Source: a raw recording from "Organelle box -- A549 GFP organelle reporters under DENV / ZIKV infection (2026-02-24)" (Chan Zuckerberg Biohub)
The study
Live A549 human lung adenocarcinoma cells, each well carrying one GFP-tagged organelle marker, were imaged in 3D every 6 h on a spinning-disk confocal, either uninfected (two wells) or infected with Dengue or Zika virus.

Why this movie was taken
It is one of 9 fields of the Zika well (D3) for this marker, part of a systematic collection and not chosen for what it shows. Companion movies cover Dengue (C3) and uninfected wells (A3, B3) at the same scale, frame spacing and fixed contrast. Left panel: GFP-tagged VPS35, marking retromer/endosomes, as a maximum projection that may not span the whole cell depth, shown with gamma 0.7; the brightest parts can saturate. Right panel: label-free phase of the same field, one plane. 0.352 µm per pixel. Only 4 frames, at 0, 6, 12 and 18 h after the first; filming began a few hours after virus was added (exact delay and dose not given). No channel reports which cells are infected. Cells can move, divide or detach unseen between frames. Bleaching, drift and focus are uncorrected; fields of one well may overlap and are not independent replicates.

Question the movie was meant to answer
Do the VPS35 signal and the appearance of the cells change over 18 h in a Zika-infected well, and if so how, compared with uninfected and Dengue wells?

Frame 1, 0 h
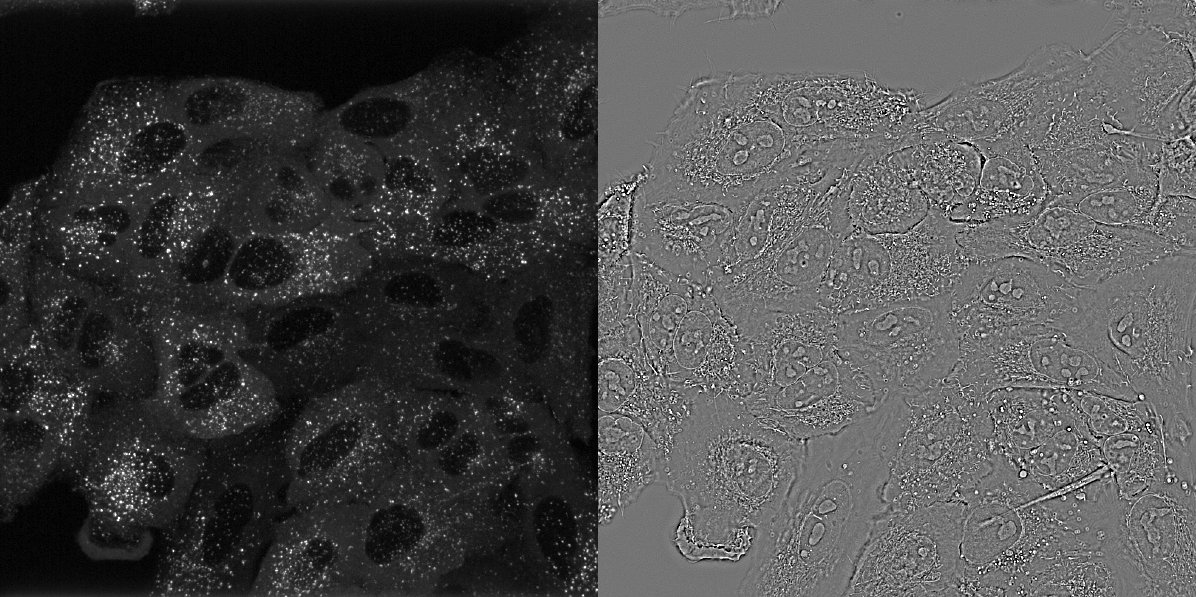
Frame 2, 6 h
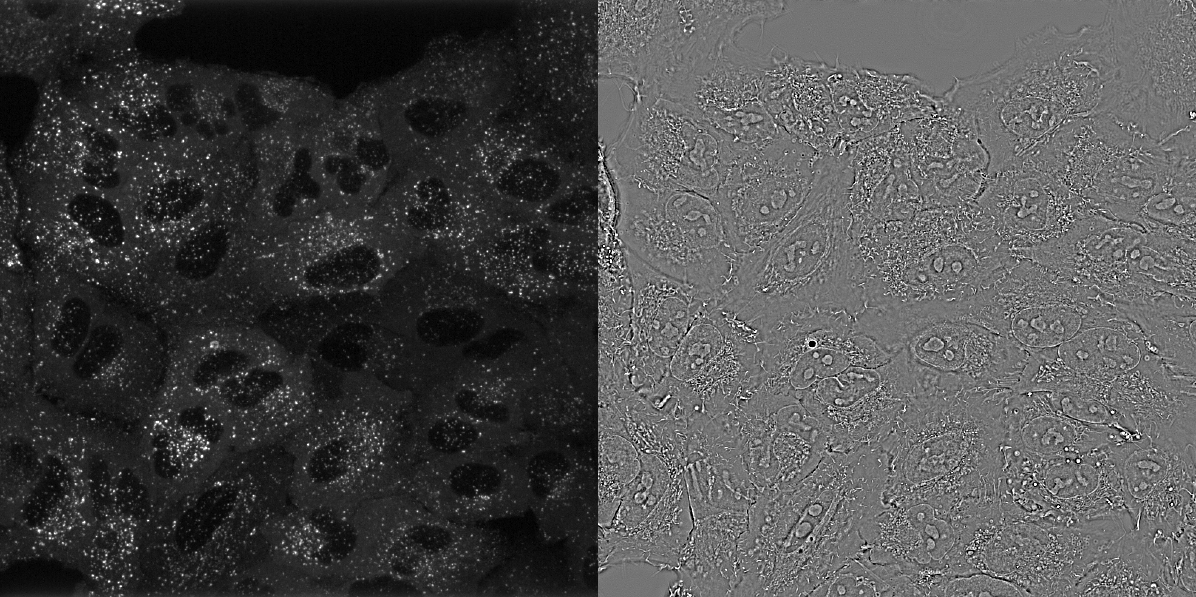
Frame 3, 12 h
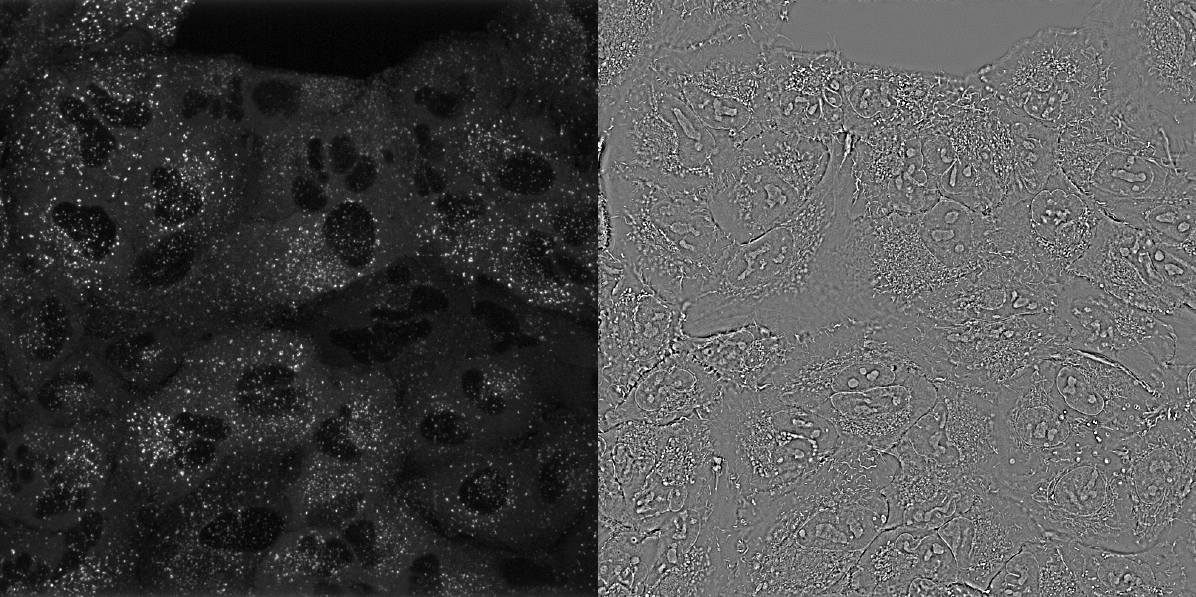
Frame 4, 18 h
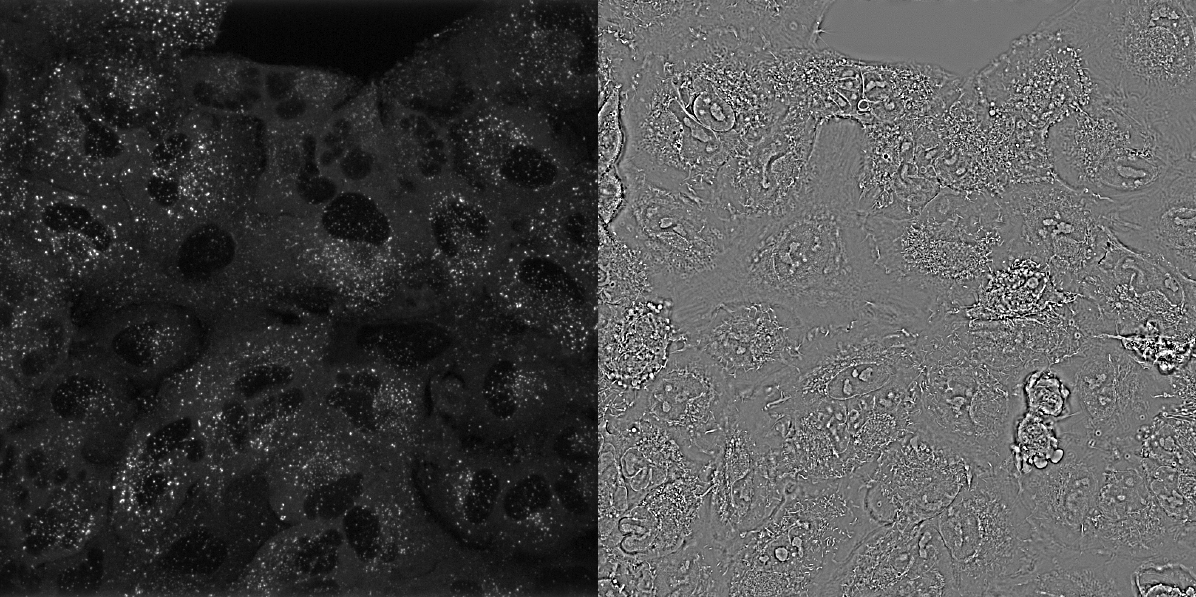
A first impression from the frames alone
Retromer endosomes gather in the concave side of bent nuclei in several cells. Seen: the bright-puncta cell packs its endosomes into a nuclear hollow at 6 h. At 12 and 18 h smaller, dimmer cells show crescent or kidney-shaped nuclei with a compact patch of VPS35 puncta in the concavity. Known: dynein gathers endosomes at the centrosome, and Zika replication membranes often build up on one side of the nucleus in A549 cells. Inference: a centrosome-centred organelle mass may indent the nucleus while endosomes collect in or around it, so this geometry might mark infected cells without a viral label. A centrosomal nuclear dent alone could give the same picture.

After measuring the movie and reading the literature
Endosomes sit in nuclear dents, infected or not
In a few cells of a Zika-treated well, endosomes cluster in a hollow on one side of a bent nucleus, but uninfected cells can show this too, so the picture does not by itself mark infected cells.

The claim that this geometry marks infected cells is not supported, and its cause cannot be tested: no infection, ER or centrosome label exists.

What is seen is narrower. In the Zika movie, five named cells have VPS35 endosomes packed on the concave side of a bent nucleus in GFP. The phase panel clearly supports the 6 h bright cell, whose nuclear outline curves around a rounded granular mass, and more weakly the two 12 h cells. The two 18 h cells are unresolved.

Projection could create part of the effect. Endosomes above or below a nucleus brighten its dark outline; simulated convex nuclei gained false dents in 84% of 25 runs. In real crops with a GFP dent, 9 of 48 readable ones looked convex in phase. The 6 h hollow survives this check.

Uninfected cells have the arrangement as well. Automated alignment within 45° was 28-33% in Zika, 29% in Dengue and 24-25% in three uninfected fields, against 25% by chance; this measure detects visible cases only partly. With condition hidden, clear GFP cases at 12-18 h were 8/45 Zika, 6/17 Dengue and 5/44 uninfected. I then scored phase and GFP together: 2/16 Zika, 5/14 Dengue and 1/18 uninfected. Neither Zika alone (p=0.59) nor both virus wells (p=0.23) differs reliably from uninfected. Most phase-supported cases come from one Dengue field, and none of nine sampled late crops from the main movie qualified.

Other results also went against the first reader. Clear cases did not become commoner with time in Zika (3/15 early, 8/45 late). Concave nuclei were somewhat commoner in late Zika (29/45 vs 19/44, p=0.057), but among them an endosome patch was less common than in uninfected cells (14/29 vs 16/19, p=0.016). On the other side, many uninfected dents proved shallow or convex in phase, and virus-well estimates lean upward, so a moderate effect remains possible.

The likeliest account is that endosomes gather at the cell centre, beside a nucleus that is often dented (the centrosome's role is inference). A viral compartment may deepen some hollows. That is published: in SNB19 cells the Zika viroplasm distorts the nucleus into a bean shape with the centrosome close by, and Dengue forms similar viroplasms more slowly (PMC8699624). All that would be new is retromer endosomes at that site, for which my searches found no report.

The deciding experiment is NS3 or dsRNA, lamin, pericentrin and an ER marker in the same cells, with dents measured from lamin, blind, in infected and uninfected wells.

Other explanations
1. Viral replication compartment denting the nucleus with endosomes at its core or edge: about 30% for the phase-supported hollows (7/30 virus-well, 1/18 uninfected). For: published bean-shaped nuclei beside the Zika viroplasm; granular mass in phase. Against: the Zika rate alone (2/16) is not separable from uninfected (1/18), 0/9 in the main movie's sample, one uninfected case, and no label.
2. Projection artefact: shown to be possible by simulation and supported in 9/48 readable real crops. It cannot account for the 6 h hollow seen in phase.
3. Lobing from crowding, abnormal division or stress, with chance puncta placement: contributes. Among late concave crops a patch (clear or borderline) was LESS common in Zika, 14/29, than uninfected, 16/19 (p=0.016), contrary to endosomes being drawn into Zika-specific dents.

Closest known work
Nearest: PMC8699624 (opened by passages). Zika in SNB19 astrocytoma cells forms a compact toroidal viroplasm beside the nucleus, which is "typically distorted into a concave 'bean-like' shape"; mature in 79% of infected cells at 24 h; centrosome and Golgi MTOC closely associated; Dengue similar but slower. Same: a one-sided concave nucleus with an organelle mass beside it. Differs: labelled ER and virus, another cell type, no VPS35 in the passages read. Left as new: only whether VPS35 endosomes gather at that site in infected A549 cells, which these data cannot show.
PMC10754076 (opened, word search gave no match; abstract): perinuclear convergence of flavivirus replication compartments; differs in no nuclear dents or endosomes under the words searched.
PMC10766649 (opened by passages): SUN2 and cytoskeleton in flavivirus replication, including A549; no nuclear-dent passage found.
PMC13517270 (opened, word search gave no match; abstract): Zika compartment assembly beside the nucleus; no dent or endosome match.
PMC11853475 (not opened, abstract only): recycling endosomes gather around the centrosome in uninfected cells; same ordinary clustering, no nuclear dent described in the opening shown.

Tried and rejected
First segmentation setting was replaced after intensity checks; a check failed on a missing function. Angle using only the ring outside the hull gave the same null. Stricter dents (6 and 8 px) left uninfected at 24-25% and Zika at 28-29%. Pooled Zika vs uninfected alignment, 51/162 vs 46/188 (Zika count rounded from percentages), p=0.15. A Zika rise at 12 h (42-50% within 45°) was dropped: uninfected also peaks then (33-36%) and Zika falls at 18 h. With borderline GFP cases added, Zika 14/45 and uninfected 16/44, p=0.66. Early Zika clear cases 3/15 against late 8/45: no growth with time. With probable phase cases added, Zika 4/16, Dengue 6/14, uninfected 2/18; p=0.39 for Zika vs uninfected, 0.17 for both virus wells.
My first impression from hand-picked cells, that deep hollows belong to virus wells, was tested in condition-hidden crops and narrowed: one definite uninfected case was found.
Limits: single reader; condition hidden but after viewing whole movies; the same cell may recur at 12 and 18 h; 24 of 72 phase crops unreadable; cells within wells not independent.

